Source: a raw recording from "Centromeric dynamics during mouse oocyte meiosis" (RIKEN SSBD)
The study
Confocal time-lapses of mouse oocytes in meiosis, covering SUMO, PIAS ligases, Sgo2 and PP2A at centromeres, and centromeric cohesion. Related recordings show SUMO3 in a conjugatable (gg) or non-conjugatable (ga) form and UBC9, the SUMO-conjugating enzyme.

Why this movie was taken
It is one of many recordings, apparently made to follow where SUMO pathway proteins are in live oocytes; the ga form is the natural comparison. The folder name indicates tagged SUMO3gg. Green is the tagged SUMO; magenta is not named for this set and is probably H2B-mCherry (chromosomes). Overlap looks whitish. Single panel, maximum projection of 10 planes 2.7 µm apart, so depth is lost and separate objects can appear to overlap. 0.085 µm per pixel, field 30 µm. 15 frames, about 9.41 min apart, 0 to 131.7 min. This is one of two recordings in the session, probably consecutive parts; the stage at the first frame is not recorded and no treatment is stated. Whole-field jumps are probably re-centring. Smoothed, gamma 0.8, one fixed contrast per channel, bleaching uncorrected: a weak channel may show mostly background, and fading need not be biological.
Question the movie was meant to answer (inferred): where is tagged conjugatable SUMO3 relative to the chromosomes, and does its distribution or level change over time?

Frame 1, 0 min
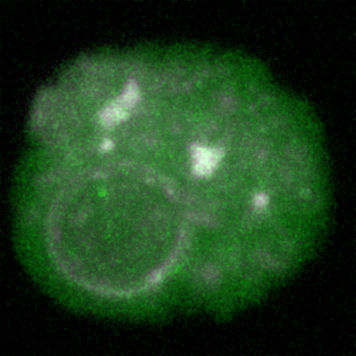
This is most likely the nucleus of a mouse oocyte in prophase I, the germinal vesicle, rather than a whole oocyte: it nearly spans the 30 µm field, whereas an oocyte is about 75 µm across. The nearly empty surroundings would then be cytoplasm. The large round body, about 12 µm across, is probably the nucleolus, rimmed by chromatin as in fully grown, transcriptionally quiet oocytes. The brighter clumps elsewhere are probably clustered pericentromeric heterochromatin, because bivalents are not yet condensed this early.

From other work, UBC9, helped by ligases such as PIAS proteins, joins SUMO through its exposed di-glycine end to lysines on target proteins, and SENP proteases remove it. Tagged SUMO3gg can therefore report conjugates as well as free SUMO, and the ga form tests which localization needs conjugation. On resuming meiosis, CDK1 drives nuclear envelope breakdown, mixing nuclear contents with cytoplasm; the movie can show whether SUMO3 then stays with chromosomes.

At present the nucleus still holds SUMO3: it fills the nucleoplasm up to a sharp drop at the nuclear edge, so the envelope is probably still intact. SUMO3 is about twice as strong on the chromatin clumps, matching endogenous SUMO, which fills the nucleoplasm and marks pericentromeric heterochromatin in maturing mouse oocytes [PMC9194678]. One small focus over the nucleolus has little chromatin signal. The lobed nuclear outline might precede breakdown, but one frame cannot show that.

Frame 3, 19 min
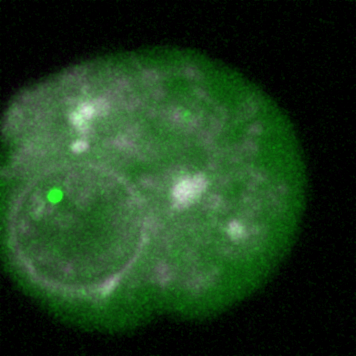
SUMO3 now gathers strongly in one compact body over the nucleolus. The site held only a faint focus at 0 and 9 min, slightly stronger at 9; by 19 min the body is about 1 µm wide, saturated, and without matching chromatin signal. Such a body probably concentrates SUMO conjugates or proteins that bind SUMO, though an aggregate of the tagged protein is possible. A PML body like those of somatic cells is less likely: mouse oocytes normally lack them, although maturing ones carry SUMO dots with DAXX or ATRX in the nucleolus [PMC9194678]. The jump may overstate the growth, because planes 2.7 µm apart can miss a body this small. A second, weaker SUMO3 focus lies beside faint chromatin in the nucleoplasm.

SUMO3 still overlaps the chromatin clumps and fills the nucleus to a sharp edge, so the envelope probably remains intact. The nuclear outline is smoother where it can be seen, one side now being out of view, so its earlier lobes look more like reversible deformation than the start of breakdown. In other mouse oocytes, cytoskeletal forces in the cytoplasm indent and agitate the nucleus this way [PMC9424315]. The clumps also shift around the nucleolus, probably through nuclear tilting or chromatin movement, with no clear sign of condensation into separate bivalents.

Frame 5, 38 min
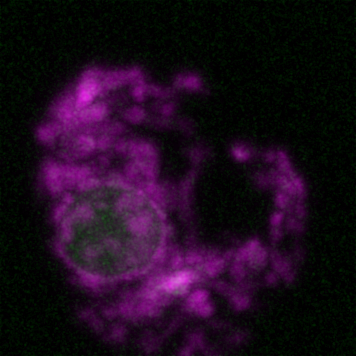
The oocyte has resumed meiosis: its nuclear envelope broke down between 28 and 38 min. At 28 min SUMO3 still filled a sharply bounded nucleus, but by 38 min that pool and its boundary are gone, while chromatin remains. A nucleus this size is only about one twenty-fifth of the oocyte's volume, so SUMO3 mixing into the cytoplasm would be diluted to near background; dispersal explains the loss better than destruction or bleaching.

Chromatin had begun to reorganize before the envelope failed. At 28 min it had already drawn away from part of the nucleus, leaving a chromatin-poor zone still full of SUMO3, and by 38 min it forms many denser masses, probably condensing bivalents, under the CDK1 activity known to drive this transition. The nucleolus has shrunk from about 11 to 9 µm, consistent with early disassembly.

Most nuclear SUMO3 was probably soluble or released at breakdown. Even chromatin keeps little, mainly at the brightest mass beside the nucleolus; weak, even signal also persists over the nucleolus. The compact SUMO3 body was still present at 28 min, though at a different place over the nucleolus, so it was probably mobile. It has now vanished, probably dissolved, though it could lie between planes.

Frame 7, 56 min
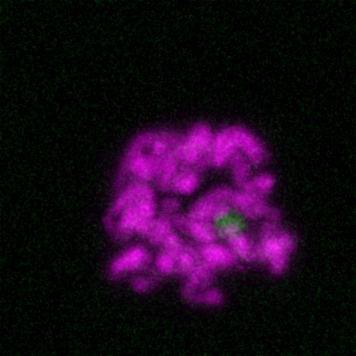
The chromosomes are gathering and condensing as the oocyte enters prometaphase I. Most of the gathering happened by 47 min: chromatin that spanned more than 23 µm at 38 min covered about 18 µm, then about 16 µm at 56 min. The nucleolus has disassembled too, as its rounded body and chromatin rim were gone by 47 min. The denser, better-separated masses at 56 min are probably condensing bivalents, though several overlap in projection. In other mouse oocytes, microtubules assemble among the chromosomes at this stage; here the force drawing them together is unlabelled.

The SUMO3 left after breakdown is being reduced to one patch. At 47 min there were two sites: a broad patch among the chromosomes, and a smaller focus on the densest chromatin, probably the mass that still held SUMO3 at 38 min. By 56 min only the patch remains, partly overlapping chromatin; it has narrowed from about 2.4 to 1.9 µm at half height and lost roughly a quarter of its signal. SUMO3 there is therefore compacting or leaving rather than still collecting. The patch may be a nucleolar remnant, since the nucleolus kept SUMO3 at 38 min, or a surviving part of the earlier body. Weak SUMO3 signal also overlies the rest of the chromatin, with no clear centromere-like set of foci.

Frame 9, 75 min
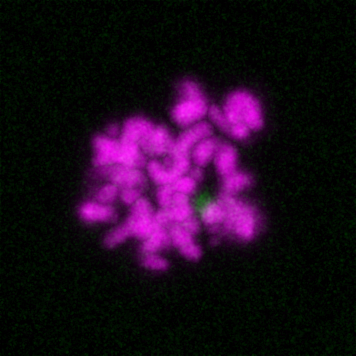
The chromosomes are now mainly compacting and separating as prometaphase I proceeds, rather than drawing closer together. The group still spans about 16 µm, so the earlier inward movement has largely stalled. Within it, broad hazy chromatin has resolved by 75 min into denser, sharper-edged rods and lumps, probably bivalents, and a gap has opened around two at the edge. The chromatin signal also brightens, which fits condensation and cannot be bleaching. In other mouse oocytes, condensin compacts bivalents while early spindle microtubules jostle them; neither is labelled here, and there is no aligned plate.

The only distinct SUMO3 focus is still the single patch, which has narrowed from about 1.9 to 1.6 µm at half height and holds less SUMO3 than at 56 min. It keeps to the same side of the group and still only partly overlaps one chromatin mass, so it is probably a persistent body held against or trapped between chromosomes. Its fainter appearance at 66 min may reflect plane sampling. The other bivalents are not free of SUMO3: a weak, even signal covers them and follows their outlines, well above the surrounding cytoplasm, although leakage from the chromatin label could add a little. It is not gathered into foci at centromeres.

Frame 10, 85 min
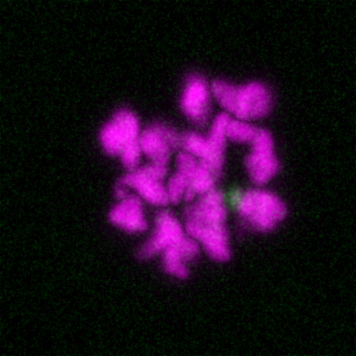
The bivalents are still individualizing within a group that no longer contracts, continuing early prometaphase I. The group spans about 16 to 17 µm, as before, but its crowded interior has opened. Dark gaps now separate many masses, and rods, a bent arm and a forked figure can be made out. I count roughly a dozen masses, fewer than the mouse's 20 bivalents, so several probably still overlap in projection. Neighbours have also changed angle and spacing, so they are being moved individually as well as compacted, probably by unlabelled spindle microtubules. There is still no plate or clear spindle axis.

The SUMO3 body persists and is slightly more compact, about 1.4 µm at half height, at the inner end of the same edge chromatin mass and facing the same gap. It kept this position while the chromosomes shifted, which favours attachment to chromatin, although confinement between neighbours would look similar. Its peak has not dimmed; the small loss of total signal comes from its narrowing and is within the earlier fluctuation. Other bivalents keep their weak, even SUMO3 signal but show no distinct foci.

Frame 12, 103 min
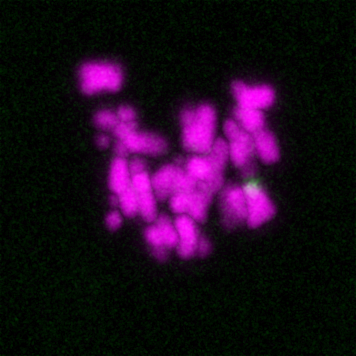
The bivalents are now being moved individually, and some are travelling away from the group, so prometaphase I has gone beyond loosening in place. One edge bivalent swung outward by 94 min, still joined to the group by a chromatin bridge or an overlapping neighbour. By 103 min it stands clear as a compact, squared block about 4 µm long. A neighbouring bivalent appears to have moved inward in that later step, if it is the same one. Opposite directions favour separate pulls or pushes over expansion of the whole group. In other mouse oocytes, bivalents travel along the surface of a still-spherical spindle toward its future equator [PMC12457643]; neither a plate nor a spindle axis is visible here. Other bivalents have sharpened into straight, sometimes paired rods, consistent with continued compaction.

The SUMO3 body has become smaller and brighter, narrowing to about 1.2 µm by 103 min with much the same total signal, so it is probably compacting, though planes passing closer to its centre would look similar. It follows the same edge chromatin: it lay mostly off chromatin at 94 min but overlaps a rod's end at 103 min. This fits a tethered body carried by a rotating bivalent, though projection could create the overlap. Meanwhile the weak SUMO3 over the other bivalents has fallen by about a third or more while their chromatin signal has not, so SUMO3 is probably leaving them, or bleaching. One body alone is not evidence for general centromeric SUMO3.

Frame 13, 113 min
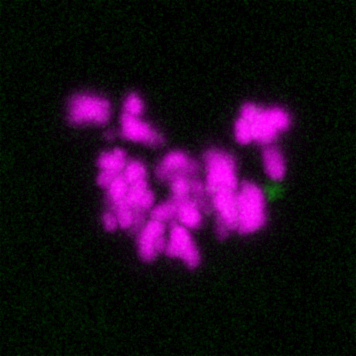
The bivalents are now being moved back and forth as prometaphase I continues, and the block that had swung clear of the group has turned back. It has moved about 2 to 2.5 µm toward the level of the others, while its nearest neighbour appears to have moved outward. A cluster on the opposite flank also shifted inward by about 2 µm. Bivalents on the far side barely moved, so this is not drift of the whole field. The group has become slightly flatter and wider, about 15 by 19 µm instead of 17 by 17, but this could be early spindle organization or simply rotation; there is still no plate.

The SUMO3 body now lies off chromatin, between the edge block and the tip of a neighbouring rod. It shifted nearly 2 µm outward while the block moved slightly inward, which weakens the idea that this bivalent tethers it. It may be loosely held between neighbours or attached to the other rod. It is as compact as before but has lost roughly 40% of its signal, through disassembly, plane sampling or bleaching. The weak SUMO3 over the bivalents has faded further too, while their chromatin signal holds steady.

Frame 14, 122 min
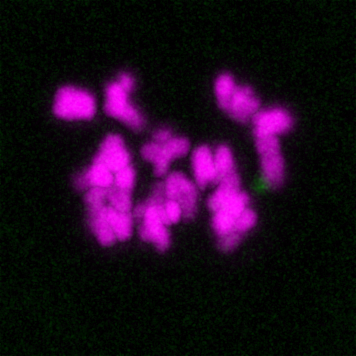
The bivalents are still being shuffled individually in prometaphase I, and crowded ones are coming apart. On the SUMO3 side, the outer lobed block has opened into two: one part swung outward by about 2 to 2.5 µm, while the other stayed beside its rod. That block was therefore probably two overlapping bivalents. The pair on the opposite flank also moved outward by 1 to 2 µm, and the innermost masses retreated slightly. The group still spans about 20 by 15 µm, so this is rearrangement rather than expansion, probably driven by unlabelled spindle microtubules. Clearer gaps now expose a cross-shaped figure, which fits homologues held by a chiasma but could be two overlapping bivalents. There is still no plate.

The SUMO3 body has shifted about 1 µm and still touches the rod's tip, while a gap has opened to the other neighbour. That favours association with the rod over trapping between the two. It is no smaller but dimmer again, perhaps because it is disassembling, though bleaching or plane sampling would look similar. SUMO3 over the other bivalents is now barely above the surrounding cytoplasm.

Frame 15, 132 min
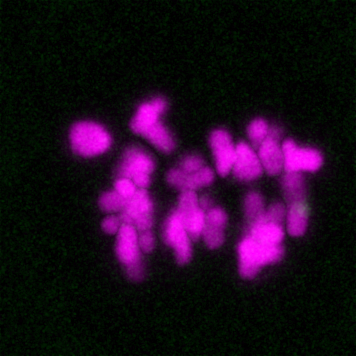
The bivalents are still being rearranged in prometaphase I, and the recording ends without a metaphase plate. That is expected about 95 to 105 min after envelope breakdown: in other mouse oocytes the spindle only starts to elongate at about 2 h [PMC12457643]. Once the shared shift of the group is discounted, two paired rods appear to have left the compact mass on the SUMO3 side and moved about 3 µm outward, while the outer pair they now adjoin moved inward by 1 to 2 µm. The reverse identities are possible, but either way neighbours moved differently, which fits individual pulls or pushes by unlabelled microtubules. The cluster on the opposite flank has loosened into separate lobes, while the group still spans about 21 by 16 µm.

The SUMO3 body, fainter again, now overlaps the same rod instead of lying beside its tip. Its continued company supports association with that bivalent, though projection could place it there. Overall, most SUMO3 left the chromosomes at envelope breakdown. A weak coat over all the bivalents lasted longer and then faded, as did the lingering focus, through loss of SUMO3 or bleaching, and no general set of centromeric foci became visible. Weak conjugate pools could remain below detection.

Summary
The system is a mouse oocyte resuming meiosis, which releases its nuclear contents and prepares its bivalents for segregation. From 0 to 28 min the nucleus held SUMO3 in the nucleoplasm and on chromatin clumps; by 19 min a compact SUMO3 body lay over the nucleolus. Chromatin was already drawing away from part of the nucleus at 28 min. The envelope broke down between 28 and 38 min, and nuclear SUMO3 fell to near background, probably by dispersing into the much larger cytoplasm. The nucleolus shrank, then disappeared by 47 min.

Chromatin gathered from over 23 µm to about 16 µm across by 56 min, then resolved into compact rods and lumps by 75 to 85 min. From 94 min individual bivalents moved outward, back and past one another, probably under forces from unlabelled spindle microtubules. Two SUMO3 sites at 47 min became one by 56 min; that patch shrank, was compact and brightest at 103 min, then faded. A weak SUMO3 coat on all the chromosomes persisted to about 85 min and had nearly gone by 122 min. At 132 min the oocyte was still in prometaphase I: no metaphase plate or homologue separation had appeared.

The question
The movie answers much of it. Tagged SUMO3 is nuclear and about twofold enriched on chromatin clumps before breakdown (0 to 28 min). At 38 min the nucleoplasmic pool is gone, leaving weak signal in the nucleolus, on the brightest chromatin beside it and faintly on the rest. Afterwards SUMO3 has two parts: a focal patch beside or overlapping chromatin, and a weak, even coat on the bivalents. The coat fades from about 94 min while the chromatin signal stays strong, so it was not merely leakage from the chromatin label. No general set of centromeric foci appears (85, 113 and 132 min), though weak centromeric conjugates could remain below detection. Bleaching and plane sampling limit the late trend.

This movie alone cannot separate conjugated from free SUMO3. In one oocyte with the ga form, SUMO3 also filled the nucleus, marked chromatin clumps and formed a body beside the nucleolus, so none of these by itself proves conjugation. There no focus remained and chromatin was near background by about 85 to 94 min, whereas a focus lasted to the end here and in a second gg oocyte. Late retention may therefore need conjugation, but one ga oocyte with missing frames is thin evidence.

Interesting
1. The nucleolus kept some SUMO3 at 38 min, after the nucleoplasm had lost it, and the second gg oocyte shows the same. It may bind SUMO3 or release it slowly. I am fairly confident of the signal, less of its cause. Photobleaching recovery, more ga oocytes and a nucleolar marker would test this.

2. One SUMO3 body appeared before breakdown, and one patch persisted afterwards, staying near the same rod from 113 min. The patch was broadest at 47 min, soon after the nucleolus dispersed, so it may be a nucleolar remnant; an aggregate of tagged protein is also possible. An ordinary PML body is less likely, as mouse oocytes normally lack them [PMC9194678]. The late association is moderately supported; continuity with the first body is uncertain. Finer, faster z-stacks, staining for endogenous SUMO2/3, DAXX and ATRX, and nucleolar and centromere markers would help.

3. Chromatin lost SUMO3 in two steps: most at breakdown, then the remaining weak coat between about 94 and 122 min, although chromatin itself remained and condensed. Proteases may have removed SUMO, or SUMO3-bearing proteins may have left. The first loss is clear; the second could include bleaching, and both mechanisms are guesses. SENP inhibition or depletion, fewer exposures, and immunostaining of oocytes fixed just before and at intervals after breakdown could separate these.

